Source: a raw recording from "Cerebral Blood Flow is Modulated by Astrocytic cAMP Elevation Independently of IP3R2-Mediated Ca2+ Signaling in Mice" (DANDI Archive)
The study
The authors express bPAC, a bacterial enzyme that makes cAMP under blue light, in mouse cortical astrocytes, and ask whether raising astrocyte cAMP changes vessel diameter and whether calcium release through IP3R2 is needed.

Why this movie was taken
It is one of many recordings, from the control group compared with bPAC mice. Female, about 12 weeks, awake; the metadata list an Itpr2 mutant strain, but this animal's exact genotype is not stated. Somatosensory cortex is seen from above with a one-photon macroscope. Albumin-mScarlet labels plasma, so surface vessels are bright. Left: fluorescence. Right: smoothed change from the first 14 s (grey none, white brighter, black dimmer; -5% to +5%). Bright lines along both walls mean widening, dark lines narrowing; one bright and one dark wall means movement. Clip 0 to 89.4 s, 150 frames about 0.6 s apart, each averaging 3 raw frames (5 Hz). Blue light 14.2 to 15.2 s; its leak can dim all vessels during the pulse. Small sideways shifts and broad brightness changes were corrected; slow, even brightening of vessels can reflect background bleaching. Scale not recorded. The recording was not selected for its content and may be uneventful.

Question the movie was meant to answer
Without bPAC, does vessel diameter change after the blue-light pulse, and if so when and where?

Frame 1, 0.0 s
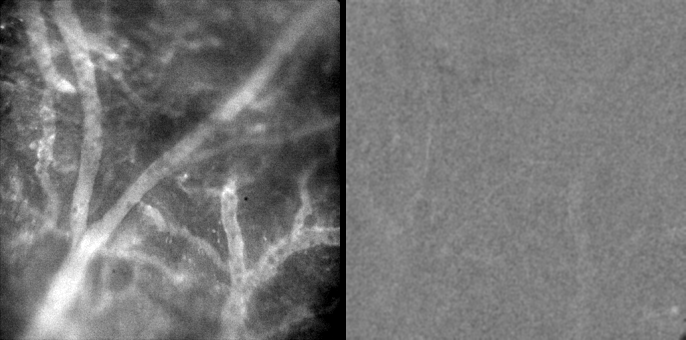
Surface vessels of the awake somatosensory cortex carry blood beneath the window, their lumens outlined by albumin-mScarlet in the plasma. Two long trunks meet in one wide vessel, and a separate tree branches nearby. Such a fork could be veins joining or an artery dividing; neither flow direction nor wall muscle is visible, so "confluence" below only names the meeting point. Bright grains along one narrow vessel may be perivascular cells that have taken up label, though that is a guess.

Arterial diameter is set by smooth muscle, which relaxes or contracts in response to neurons, endothelium, blood gases, arousal and probably astrocytes, whose endfeet wrap the vessels that dive into the cortex. Veins mostly follow passively. This control mouse should lack bPAC, so blue light should not raise astrocyte cAMP; any response after the pulse would point to light, heating, arousal or spontaneous vasomotion instead.

For now the vessels are at resting tone, before any light. The change map is almost uniformly grey, with only a faint bright line along one wall of a long trunk and weaker traces on the short upright vessel. Without a clear matching line on the opposite wall, the trunk's trace could be slight brain movement or a small resting fluctuation, not established dilation.

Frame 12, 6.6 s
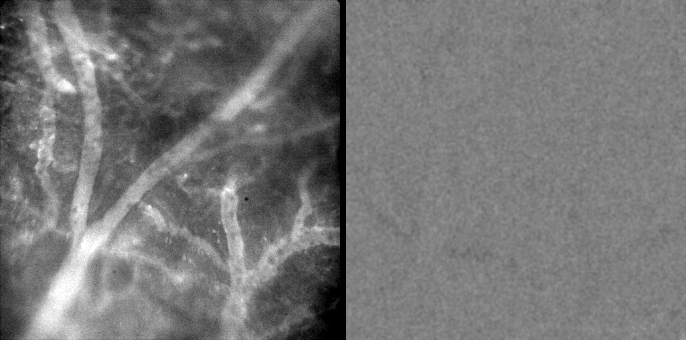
The two joining trunks start slightly wide and settle toward a steady resting diameter, still before the blue light. Over the first 4 s both are about 2 to 3% wider than the level they reach by 6.6 s, while the short upright tree holds its diameter. The faint line along one wall of the upright trunk comes and goes: it is clearer at 1.2 s, weaker at 2.4 and 3.6 s, and back at 4.2 s. At 3.0 and 4.2 s short pieces also mark its opposite wall, with partial traces on the diagonal trunk. By 5.4 s these have faded, and at 6.6 s only weak dark smudges remain among the small branches near the confluence, too slight to call constriction.

Spontaneous vasomotion in the awake cortex is typically a slow cycle of around ten seconds as arterial smooth muscle contracts and relaxes together. A shared, slow change of this size could be such a fluctuation, though the second-to-second flicker and the mostly one-sided lines suggest small brain movements on top. The branches near the confluence also brighten briefly at 1.2 and 3.0 s, so that behaviour needs no light. These frames belong to their own reference period and set the noise level that any later response must exceed.

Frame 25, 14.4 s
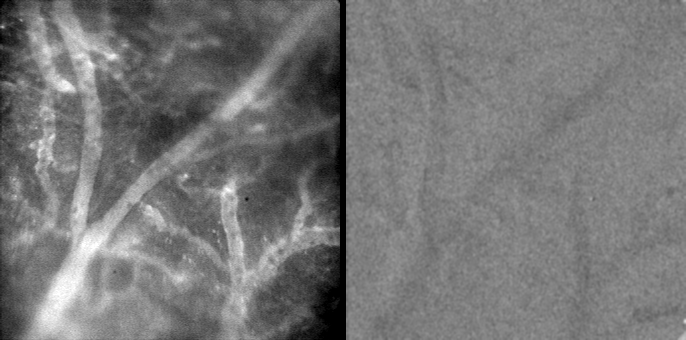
The vessels reach the blue-light pulse still at resting tone, with no established widening or narrowing. Before the light, the upright trunk shows a thin dark line along the wall facing away from the diagonal trunk: present at 10.2 to 10.8 s, nearly lost at 11.4 s and clearer at 12.6 to 13.2 s. Only short, fainter pieces mark the opposite wall, and at 10.2 s the diagonal trunk darkens along its wall facing the upright trunk. Trunk diameters stay within about 1% of their level over the preceding seconds, so a small brain movement or a tiny fluctuation in tone fits, but not a clear smooth-muscle contraction. At 13.8 s, still before the light, the small branches near the confluence brighten briefly.

At 14.4 s, about 0.2 s into the pulse, the diagonal trunk, the vessel below the confluence and the short upright tree dim faintly and broadly across their lumens. Plasma label dropping at once in separate vessels, without paired wall lines, fits blue-light leak. Known neurovascular responses usually take around half a second or more to begin, and an astrocyte cAMP pathway, probably absent here, would also need time to act on the wall. Any real diameter change would have to outlast the pulse and appear at both walls.

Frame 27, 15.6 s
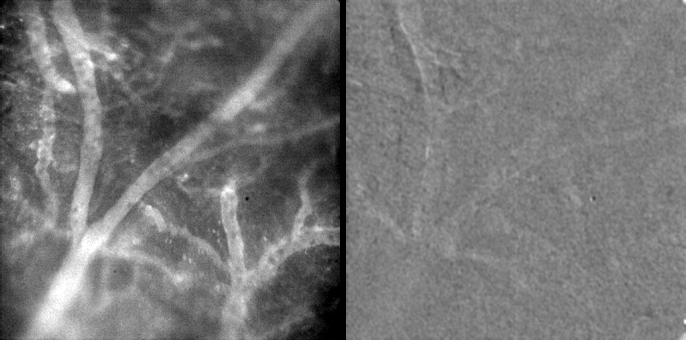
The upright trunk may be just starting to widen as the vessels come out of the pulse, but the change is still too small to separate from brain movement. The broad dimming of the diagonal trunk and the short upright vessel has nearly gone by 15.0 s, around the end of the pulse. Such rapid recovery in separate vessels supports light leak rather than a wall response.

At 15.0 s the brain also shifts sideways, by roughly one-twentieth of a trunk's diameter, and is only partly back by 15.6 s. Then, about 0.4 s after the light goes off, a bright line appears along the upper upright trunk, on the wall facing away from the diagonal trunk, with weak dark streaks on the opposite side. The upright trunk is about 3% wider than before the pulse, the diagonal trunk about 1%. Fine bright traces also appear along small branches near the confluence, while the tissue beside the upright trunk looks grainier. The mouse may have flinched at the flash, but its behaviour is not shown. Since 1.4 s is long enough for arterial smooth muscle to begin relaxing, both movement and early dilation are possible; dilation would need the line to persist and the opposite wall to brighten.

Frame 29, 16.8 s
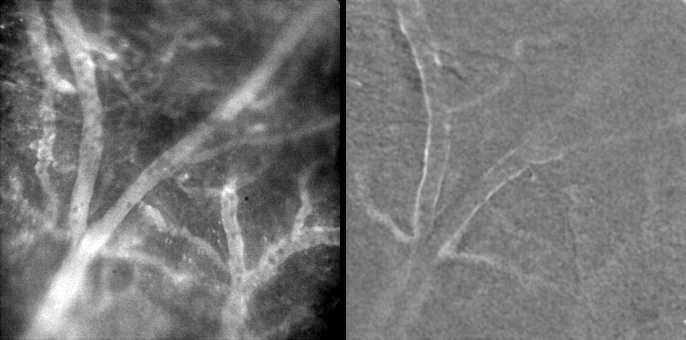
The two joining trunks now widen clearly, from about 2 s after light onset. At 16.2 s the upright trunk is already about 8% wider than just before the pulse and the diagonal trunk about 4%; by 16.8 s this reaches about 14% and 8%. The bright line first runs down the upright trunk's wall facing away from the diagonal trunk, and a weaker line then marks its opposite wall, but both walls move outward by nearly equal amounts, so this is mainly a change of diameter. The lower diagonal trunk brightens along both walls, and the vessel below the confluence is also wider, by about 6%. Mixed light and dark marks near the top of the upright trunk suggest some shift remains.

Small branches entering the confluence also brighten, while the separate short upright tree shows no widening. Without bPAC, astrocyte cAMP is an unlikely cause. If the trunks are arteries, smooth muscle is probably relaxing through arousal or a direct effect of light; in anesthetized mice without light-sensitive proteins, blue light dilates surface arterioles but not neighbouring veins (PMC5290324). If they are veins, a pressure rise from body movement could distend them passively. Spontaneous fluctuation also remains possible.

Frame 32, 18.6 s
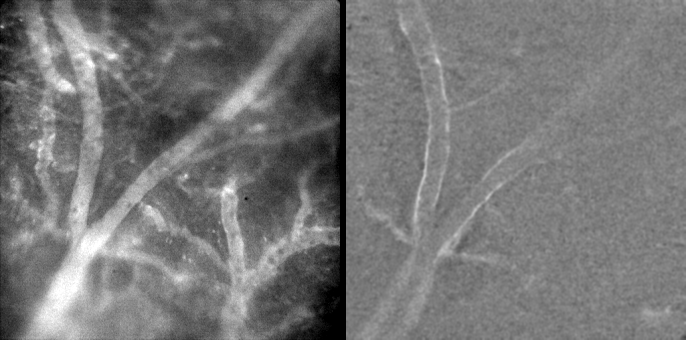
The two joining trunks reach their widest at about 17.4 s, 3 s after light onset, and are still near that peak at 18.6 s. The upright trunk is then about 14 to 16% wider than just before the pulse, the lower diagonal trunk about 9% and the vessel below the confluence about 8%; the far part of the diagonal trunk changes little. From 16.8 to 18.0 s the upright trunk's wall facing away from the diagonal trunk looks the brighter one, and by 18.6 s its upper opposite wall has caught up, yet the two walls are displaced outward about equally throughout. The brightness difference therefore says little about unequal wall motion.

The small branches entering the confluence fade, so part of their earlier brightening may have been movement or focus. The short upright tree still does not widen, which argues against uniform relaxation of all surface vessels. A widening this large and fast, shared by a trunk, its partner and the vessel they meet, fits arterial smooth muscle relaxing better than passive venous filling, though wall muscle is not seen. Having outlasted the pulse by over 3 s, this is not light leak, but one trial cannot separate a light or arousal response from spontaneous dilation.

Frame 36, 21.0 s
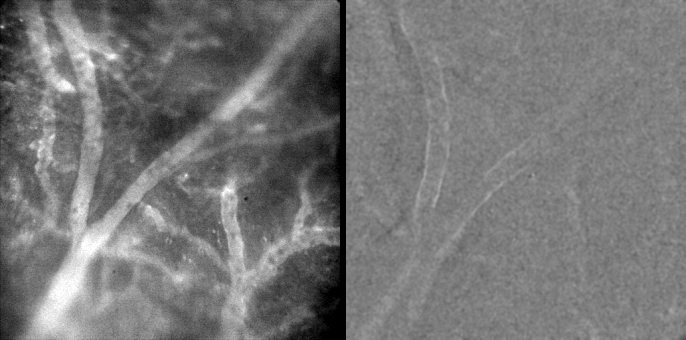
The two joining trunks are narrowing back toward resting diameter and, by 21.0 s, 6.8 s after light onset, have lost roughly half of their widening. The upright trunk has gone from about 15% to 7 or 8% above its pre-pulse diameter, most steeply between 18.6 and 19.2 s. Both walls of the upright trunk and of the lower diagonal trunk keep their paired bright lines, but these weaken, and on the upright trunk they become nearly equal. The small branches at the confluence are almost gone by 21.0 s while the trunk walls persist, which helps separate real widening from movement or focus change.

The wide vessel below the confluence carries faint, broad bright edges on both sides and is itself about 5% wide of rest, so the widening continues through the junction. If this is an artery, smooth muscle is regaining tone; if a draining vein, its wall would be recoiling as pressure or inflow falls. Brief evoked arterial dilations often recover within several seconds, and this time course fits that, without proving it. The short upright vessel shows only a new, weak trace and no measurable widening.

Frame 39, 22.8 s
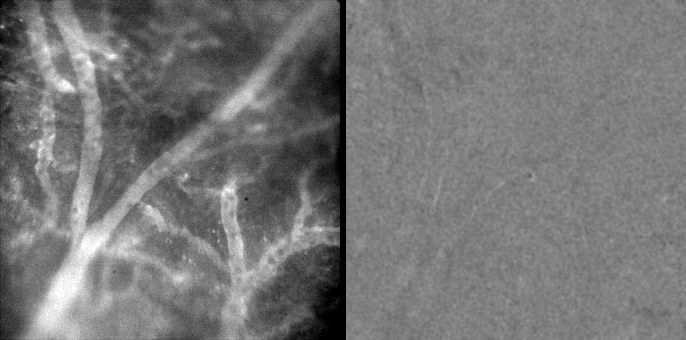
The two joining trunks continue a gradual return toward resting diameter and are still slightly wide at 22.8 s, 8.6 s after light onset. The upright trunk is about 6% above its pre-pulse diameter at 21.6 s and about 4 to 5% above it at 22.2 and 22.8 s; the diagonal trunk falls from about 4% to 2 to 3%. Their paired wall lines fade over the same frames, as do the faint edges of the wide vessel below the confluence, leaving a short bright line low on the upright trunk's wall facing the diagonal trunk and a faint trace on one wall of the diagonal trunk.

The lines become hard to see before the widening has ended, because a small remaining change falls close to the noise. The decline has no sudden step that would call for a pressure drop: it fits smooth muscle regaining tone over several seconds, if these are arteries, although slow venous recoil would look similar. No paired dark lines appear, so the trunks have not constricted below their resting level.

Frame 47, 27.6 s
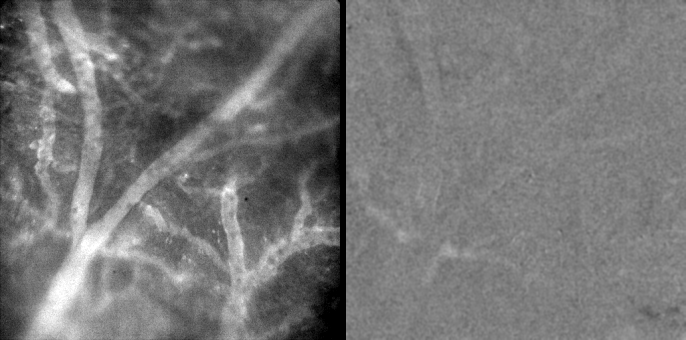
The two joining trunks finish returning to resting diameter, which they reach at about 25 s, 11 s after light onset. A residual widening of about 3 to 6% persists to 23.4 s, where thin bright lines again mark both walls of the lower upright trunk; it falls to 1 to 3% by 24.6 s and is near the noise after that. This is the tail of one dilation rather than a second one, and its smooth decline suits smooth muscle regaining tone, or a vein slowly recoiling.

At 25.8 s both trunks darken along their corresponding sides, while the upright trunk keeps a short bright line opposite. That pattern fits sideways brain movement rather than constriction, and it fades by 27.0 s.

The small branches entering the confluence brighten at 23.4 s, and again at 27.6 s, within 0.6 s of a frame in which they were barely visible. They brighten broadly rather than at paired walls, so a focus change with body movement is possible, but in vessels this narrow a brief widening or filling would look the same. No sustained second dilation or undershoot follows.

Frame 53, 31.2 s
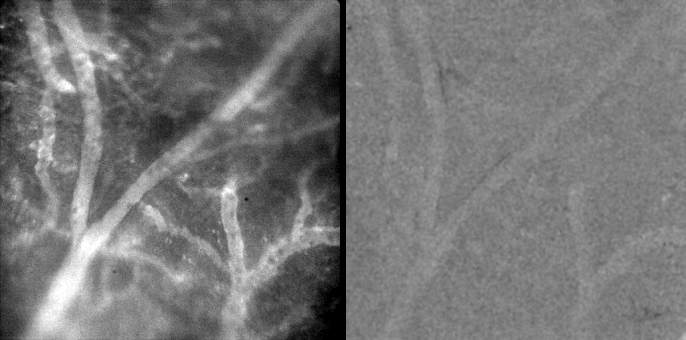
The two joining trunks stay at resting diameter 14 to 17 s after light onset, neither widened again nor narrowed below their pre-pulse level. From 28.2 s thin dark lines mark parts of the upright trunk's walls, mainly high on the wall facing the diagonal trunk, with weaker pieces opposite lower down; the diagonal trunk darkens only on its wall facing the upright trunk. The lines weaken around 30.6 s and return at 31.2 s. Because trunk diameters remain within about 1 to 2% of the level before the light, these patchy, flickering lines fit a small shift or sharper focus better than an undershoot from arterial smooth muscle regaining tone or a vein draining.

The trunk lumens brighten faintly and evenly, joined by the short upright tree at 31.2 s. Plasma label rising across separate vessels without bright wall pairs suggests background bleaching, perhaps with focus, rather than dilation. The confluence branches have largely faded by 28.8 s, so their brightening at 27.6 s was a passing movement or filling event.

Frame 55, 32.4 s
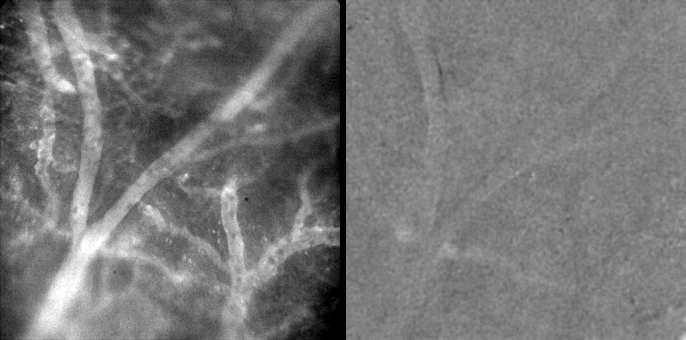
The two joining trunks stay near resting diameter 18 s after light onset, while the small branches entering the confluence brighten again. At 31.8 s the diagonal trunk darkens along its wall facing the upright trunk; by 32.4 s that line is gone and a thin bright line runs along the opposite wall and into its fine side branch. At 32.4 s the upright trunk is about 3% wider, close to the limit of detection and without paired wall lines, while the diagonal trunk is unchanged. A small brain shift explains the changing lines, and a slight, brief distension of the upright trunk is possible. Its short dark line, high on the wall facing the diagonal trunk, persists without a partner and does not amount to an undershoot.

The confluence branches brighten broadly within 0.6 s, as at 23.4 and 27.6 s. This recurrence could reflect repeated body movements changing focus. A short pressure-driven filling is also possible, and would suit the small widening of the upright trunk; smooth muscle would be slow for such a jump. The short upright tree loses its even brightening at the same time; bleaching would not reverse, so focus probably contributes to these shared brightness changes.

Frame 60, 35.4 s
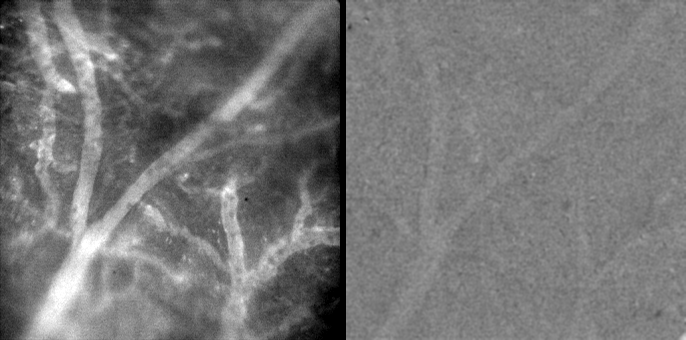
The two joining trunks settle to resting diameter 18 to 21 s after light onset, so the earlier dilation has neither returned nor given way to clear constriction. The upright trunk stays about 2 to 4% wide at 33.0 and 33.6 s, with little change in the diagonal trunk, and is back within about 1% by 35.4 s. The upright trunk's dark line high on the wall facing the diagonal trunk nearly vanishes at 33.0 s, reappears weakly and is lost by 35.4 s, which gives no support for an undershoot.

The branches entering the confluence fade over about 1.2 to 1.8 s, more slowly than they brightened, and together with the upright trunk's slight widening. Small vessels emptying after a brief pressure rise would look like this, though the brain settling after a small movement remains possible.

From 34.2 s plasma label brightens faintly and evenly across both trunks and the vessel below them, joined by parts of the short upright tree at 35.4 s. Its return as the branches fade suggests that small focus changes come and go on top of slow background bleaching.

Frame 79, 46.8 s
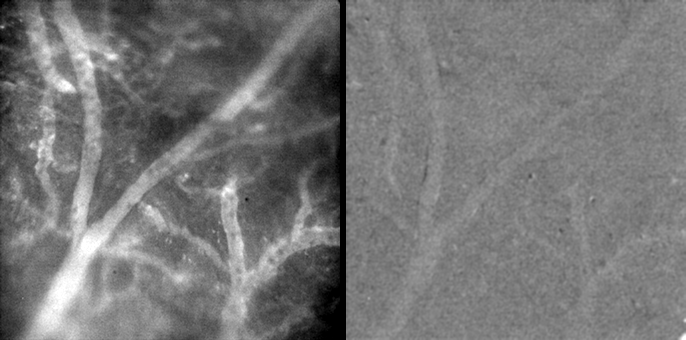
The trunks hold resting diameter 23 to 33 s after light onset; on average they are no narrower than in the seconds just before the pulse. A dark line appears on the upright trunk by 37.2 s on its wall facing away from the diagonal trunk, is longest at 40.8 s, then shortens but remains at 46.8 s. The same wall carried a similar dark line before the light, at 10.2 to 13.2 s, so it is not a consequence of the dilation. The facing wall darkens only intermittently and higher up. A lasting small tilt or drift of the brain explains this better than smooth muscle overshooting its resting tone.

The diagonal trunk shows no lasting narrowing: its facing wall darkens at 37.2 and 45.0 s, clearing between, and only at 40.8 s do staggered pieces mark both walls, as the small branches at the confluence dim. By 41.4 s the diagonal trunk and its fine side branch brighten instead, so any narrowing was slight and under 1 s long.

By 42.0 s plasma label brightens in the short upright tree, fades there, then rises broadly by 46.8 s in both trunks, the short upright tree and the narrow grainy vessel. This supports continuing background bleaching, intermittently masked by focus, rather than renewed dilation.

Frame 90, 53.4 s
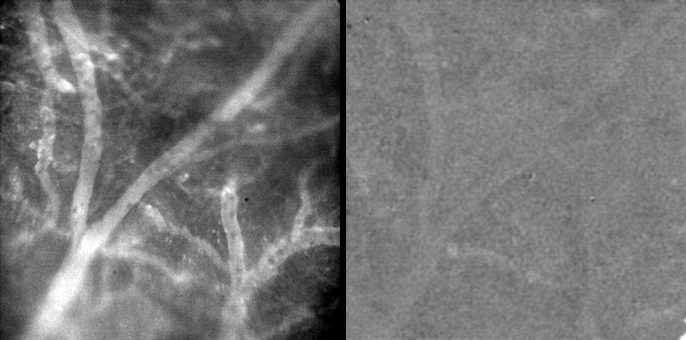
The two joining trunks show no new widening or clear constriction 32 to 39 s after light onset. On the upright trunk, the short dark mark on the wall facing away from the diagonal trunk never spreads or gains a partner. It weakens around 50.4 to 51.0 s, returns at 52.2 s and is nearly lost at 53.4 s. Such a short, one-sided mark fits a small lasting tilt of the brain better than smooth-muscle tone. The diagonal trunk's dark line on its facing wall at 52.2 s is also unpaired and has gone by 53.4 s.

At 49.8 s the small branches entering the confluence brighten while both trunks stay evenly bright, then fade over the next second. At 53.4 s one of these branches brightens broadly again, having been barely visible at 52.2 s, while the even brightening of both trunks fades. Because the trunks behave differently in the two events, their dimming is not part of one fixed response. Another body movement changing focus could explain the second, as the wall mark disappears with it; brief filling of the small vessels remains possible for both.

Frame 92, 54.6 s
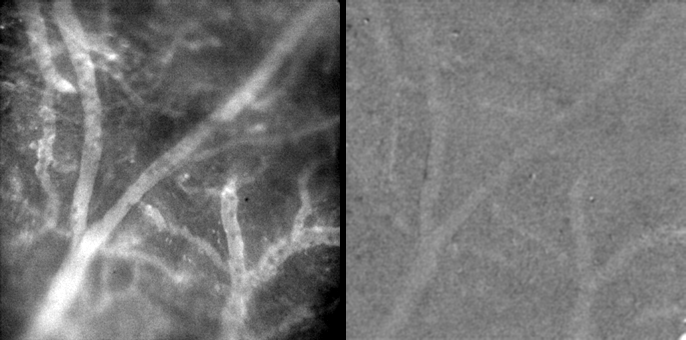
The vessels keep their resting diameter 40 s after light onset, as the brain probably settles back from the brief movement at 53.4 s. Plasma label brightens evenly across the lumens of both trunks, the vessel below them and the short upright tree, faintly at 54.0 s and more clearly at 54.6 s, with a weaker trace along the narrow grainy vessel. None of these vessels gains paired bright walls, so smooth-muscle relaxation is not the likely cause. Over the same 1.2 s the small branch entering the confluence fades, and a short dark mark returns on the upright trunk's wall facing away from the diagonal trunk.

This joint reversal supports a focus change that had briefly hidden the slow effect of background bleaching. Bleaching alone would not rise this fast. A higher plasma fraction in the blood could also brighten lumens, but it would not explain the branch fading or the wall mark returning.

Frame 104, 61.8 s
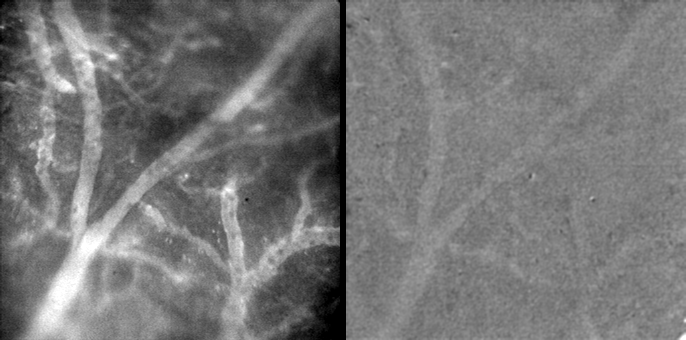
The trunks hold near resting diameter 40 to 48 s after light onset, with no sustained paired wall lines to suggest changing smooth-muscle tone or passive distension. Plasma label stays evenly brighter across both trunks and the vessel below them, as expected if slow background bleaching continues. The short dark mark on the upright trunk's wall facing away from the diagonal trunk remains at one spot without a partner, so a small lasting tilt still fits better than an undershoot. The diagonal trunk's wall facing the upright trunk darkens only briefly, at 55.8 and 60.6 s, probably through small movements.

At 61.8 s the small branches entering the confluence brighten again, while the short upright tree, clearer at 60.6 s, fades. This time the trunks stay bright, so the opposite changes at 53.4 s were not a fixed pairing. Uneven focus across the curved cortical surface could explain this, though brief filling of small veins remains possible.

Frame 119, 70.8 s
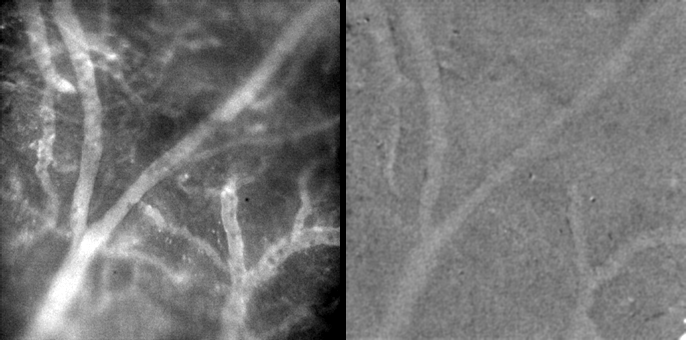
The trunks show no coordinated change in diameter 48 to 57 s after light onset, so neither wall tone nor passive distension has changed along the whole fork. The higher part of the upright trunk alone measures about 2 to 3% wider from 62.4 s, while its lower part stays within about 1% and the diagonal trunk does not widen. At 63.6 s the small branches entering the confluence are bright again and the diagonal trunk's edges look slightly brighter, but by 64.8 s both signs have gone. Without paired lines along both trunks, these are too weak and local to separate from movement.

As those branches fade, the short upright tree brightens instead, while the oblique branch running into it was already bright. Plasma label switching between neighbouring vessels within 1.2 s fits a tilt or focus change across the curved cortex. Small vessels filling in turn remains possible, but no paired wall lines support it.

By 70.8 s plasma label is evenly brighter in both trunks, the short upright tree and the narrow grainy vessel, consistent with continuing background bleaching. The dark marks high on the upright trunk's wall facing the diagonal trunk lack a clear partner, so a small shift fits better than constriction.

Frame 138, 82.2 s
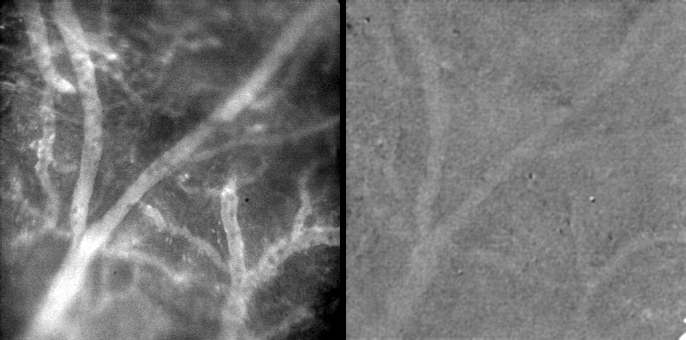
The trunks hold near resting diameter 57 to 68 s after light onset: plasma label rises and falls evenly across their lumens, with no paired wall lines to suggest changing smooth-muscle tone or passive distension. The even brightening weakens at 72.6 s, most in the diagonal trunk and the vessel below the confluence and least in the upright trunk; it has partly returned by 74.4 s and is strong around 78.6 to 80.4 s. Bleaching cannot reverse, so focus changes, probably from body movement, are likely superimposed on its slow drift. At 74.4 s the diagonal trunk darkens thinly along its wall facing the upright trunk, but this is gone by 78.6 s and fits a small shift better than constriction.

By 80.4 s the small branches entering the confluence and the diagonal trunk's fine side branch brighten, while the short upright tree, clear at 78.6 s, fades; the confluence branches weaken again by 82.2 s. This repeats the switch at 61.8 s and again suggests tilt across the curved cortex, though small vessels filling briefly remains possible. No late, sustained dilation has followed the early one.

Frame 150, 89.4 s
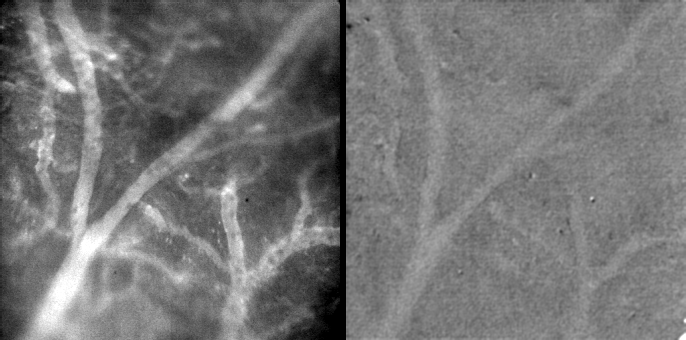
The trunks end the recording near resting diameter, 68 to 75 s after light onset, with no lasting change in smooth-muscle tone or passive distension. Plasma label stays evenly brighter across both lumens and the vessel below them, weakening in the upright trunk at 83.4 and 87.0 s before recovering, as expected if small focus changes ride on slow bleaching. The upright trunk's short dark mark, on its wall facing away from the diagonal trunk, is back from 84.6 s, still local and unpaired, so a small tilt remains likelier than constriction. Thin dark marks on the diagonal trunk are also one-sided. The short upright tree and the diagonal trunk read 2 to 3% narrower by the end, a slow drift without paired dark lines that may come from focus rather than tone.

Over the whole clip, the only convincing diameter change is the widening of the joined trunks and the vessel they meet, which began about 2 s after light onset, peaked at about 3 s and was over by about 11 s. Its speed and size suggest arterial smooth muscle relaxing. Without bPAC, it probably reflects arousal, a direct light effect or spontaneous fluctuation. One trial, with vessel type unproven, cannot decide among them.

